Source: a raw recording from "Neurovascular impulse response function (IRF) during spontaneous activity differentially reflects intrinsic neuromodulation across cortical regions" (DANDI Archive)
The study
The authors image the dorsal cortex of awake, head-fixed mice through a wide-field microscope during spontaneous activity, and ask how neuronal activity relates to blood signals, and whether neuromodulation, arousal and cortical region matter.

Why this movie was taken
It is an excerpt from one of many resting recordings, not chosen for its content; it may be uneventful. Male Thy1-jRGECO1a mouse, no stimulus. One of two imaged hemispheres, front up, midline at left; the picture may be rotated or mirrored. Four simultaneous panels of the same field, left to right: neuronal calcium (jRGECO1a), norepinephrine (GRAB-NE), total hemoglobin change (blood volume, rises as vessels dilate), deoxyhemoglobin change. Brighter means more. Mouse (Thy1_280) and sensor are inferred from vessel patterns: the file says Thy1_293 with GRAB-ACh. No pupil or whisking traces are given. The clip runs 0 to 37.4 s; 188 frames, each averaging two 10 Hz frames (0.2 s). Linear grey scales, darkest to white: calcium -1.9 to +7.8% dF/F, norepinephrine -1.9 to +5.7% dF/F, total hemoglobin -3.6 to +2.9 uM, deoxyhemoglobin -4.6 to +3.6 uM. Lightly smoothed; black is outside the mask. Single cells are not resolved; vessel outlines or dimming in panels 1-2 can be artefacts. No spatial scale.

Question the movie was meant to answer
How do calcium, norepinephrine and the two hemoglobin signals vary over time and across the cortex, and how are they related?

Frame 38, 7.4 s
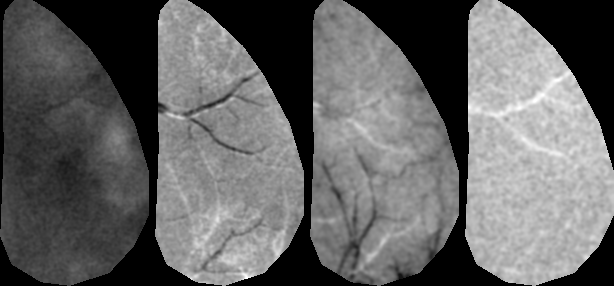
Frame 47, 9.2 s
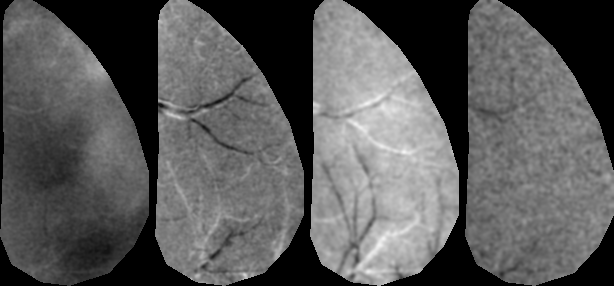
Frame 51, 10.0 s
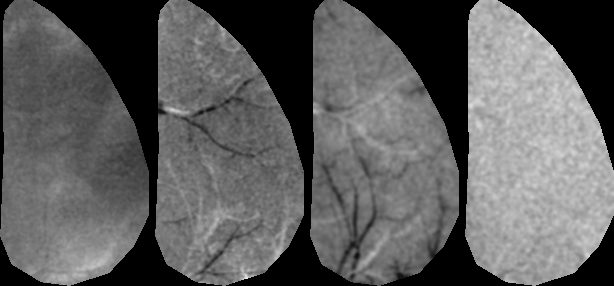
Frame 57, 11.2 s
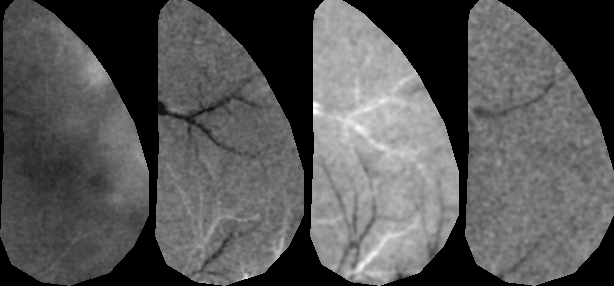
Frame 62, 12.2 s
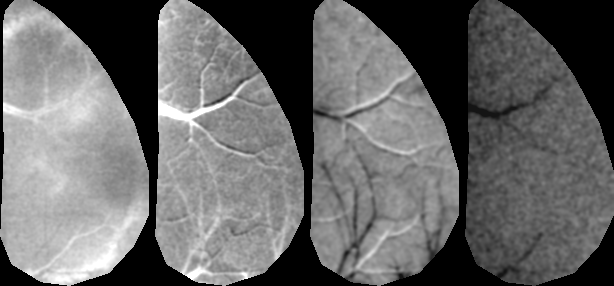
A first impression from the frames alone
Broad medial-posterior calcium pulses recur at blood-volume troughs and precede each refilling, while lateral cortex stays out. Seen: short calcium pulses with similar maps recur near 2.8-3.2, 4.6-4.8, 10.0, 16.4-16.8, 18.6-19.2, 25.6, 31.2 and 34.8-35.2 s. Most fall at or near low total hemoglobin, and filling follows within about 0.5-1 s. Lateral neurons barely join and often fire between pulses. Established: neuronal activity dilates arterioles with about this delay. Inference: a recurring mode of about 2 s may set hemisphere-wide filling, or low volume, low oxygen or a brainstem rhythm may trigger the neurons. The second direction (trough to pulse) is not explained by ordinary coupling. Rival: less absorption at the trough could brighten jRGECO1a, but that would not spare lateral tissue when the trough is nearly uniform.

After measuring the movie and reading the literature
Medial cortex pulses precede widespread blood refilling
In six clips from four presumed resting mice, brief nerve-cell activity in the middle and back of the cortex came 0.6-0.8 seconds before a widely shared rise in blood volume, but low blood volume reliably came before the bursts in only some clips, and what causes what was not tested.

What could not be tested comes first. These are unperturbed excerpts without breathing, blood pressure or an inert red fluorophore, so cause is open throughout.

The first reader saw real events. All eight listed pulses are there: medial and posterolateral calcium jump within one frame while lateral calcium falls. Six of eight begin within 0.2 s of a blood-volume trough. Detecting pulses objectively gives the same result in this clip (p=0.006), though a third of troughs carry no pulse and the largest medial events do not start at deep ones.

The two halves of the claim then separate. Medial-minus-lateral calcium leads mean total hemoglobin by 0.6-0.8 s in six of six movies from four presumed mice. This survives other region outlines and removing same-time hemoglobin from the calcium. Event-triggered rises are significant in five of six. Widespread is the right word, not whole-hemisphere: the lead to lateral blood passes p<0.05 in five of six and to frontal blood in four of six. The trough before the pulse is less general. By either timing it appears in two of the five other movies, one of them contiguous with this clip, and in neither 16124036 nor 16124038.

Does low volume trigger neurons? The evidence is weak but not nil. Past hemoglobin slightly improved prediction of the next medial signal in three of twelve tests, including deoxyhemoglobin in the main clip, by at most 0.018 in R2. A shared driver such as breathing or arousal would do the same. Ordinary coupling explains part of the trough, since medial cortex is quiet before pulses: a filter trained on other movies predicts -0.42 of -0.68 z. A filter trained within the clip predicts almost none, so the remainder is open. The norepinephrine panel cannot decide, because it mirrors blood volume and outlines vessels.

The part worth pursuing is lateral cortex. Its blood is better predicted by medial than by its own calcium in six of six movies. But lateral signals are smaller, local coupling persists in some movies, and clean one-region pulses are too few.

Averaging cannot create such a lead, but short clips may favour a rhythmic stretch. The nearest opened work splits hemodynamics into global and local parts (PMC4922613); what remains is the calcium map that leads the global part. The source paper could not be found; its abstract already covers forward coupling. My verdict is a solid, mostly expected forward relation, with an unproven trigger and an unproven spatial twist.

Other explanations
1) Low volume or oxygen helps trigger pulses. About 12%, not excluded. For: past deoxyhemoglobin slightly improves held-out prediction of the medial-minus-lateral signal in 2 of 6 (R2 gain 0.018 main, 0.013 16124019; 0 of 100 shifts as large), past HbT in 1 of 6 (0.011, 16124038). Against: no significant gain in the other 9 of 12 tests; no gain from HbT in main (-0.015); the within-movie version shows none. A deoxyhemoglobin lead could equally be a shared driver.
2) Common arousal, brainstem, breathing or movement driver. About 20%, compatible with forward coupling. For: HbT is nearly uniform (pixel-global r 0.82-0.94), and the small deoxyhemoglobin lead. No traces fine enough to test.
3) Hemoglobin absorption brightens the red sensor. Under 3% as the source of pulses: medial rises while lateral falls in the same frame, and the lead survives regression in 6 of 6. Residual vessel outlines and uniform offsets are present. The inert-fluorophore test cannot be run.
4) Norepinephrine constriction before pulses: not testable. The NE panel mirrors HbT (r -0.57 to -0.90 at 0 to -0.2 s) with vessel shapes, although adding it raises HbT prediction to 0.57-0.95.
5) Aliased heartbeat: unlikely to lock to one calcium map in four mice (inference).

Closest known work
Nearest: PMC4922613 (opened, passages). Same: hemodynamics in awake mouse cortex as a large global plus a local component. Differs: no neuronal map, no trough phase. What is left as new: which calcium map leads the shared signal at sub-second lag, and that lateral blood follows it.
PMC10592480 (opened, passages): Thy1-jRGECO1a with hemoglobin, awake; cites prior work that resting hemodynamics are largely predicted by excitatory activity. Differs: correlation states, <0.25 Hz, 1.5-s lag.
PMC11209646 (opened, passages): global hemodynamic-voltage correlation about 0.13 at 0.53 s; arousal coupling differs by region.
PMC11792086 (opened, passages): coupling differs by region.
PMC11177117 (opened, passages): similar imaging system; 3-9% jRGECO1a crosstalk into the 470-nm channel.
PMC12604857 (not opened, abstract): nNOS neurons, neural activity and vasomotion.

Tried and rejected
My first statement that past hemoglobin adds nothing was narrowed: with a shift null, 3 of 12 tests show small gains. "Whole hemisphere" was narrowed: medial calcium leads frontal HbT at p<0.05 in 4 of 6 (p=0.053 and 0.087 in 16124028 and 16124019), and within-movie prediction of frontal HbT was 0.04 in 16124005. The joined 75-s trace was not relied on (jump at the join). NE as regressor rejected as evidence. Excerpting and averaging: two- or three-frame means (0.2-0.3 s) limit lag precision and could hide fast onsets but cannot create a 0.6-0.8 s lead; short clips (37-56 s) limit event counts and could favour a rhythmic stretch such as the main clip, which may be why the trough phase is strong there. Panels are surface sums; depth is unknown.

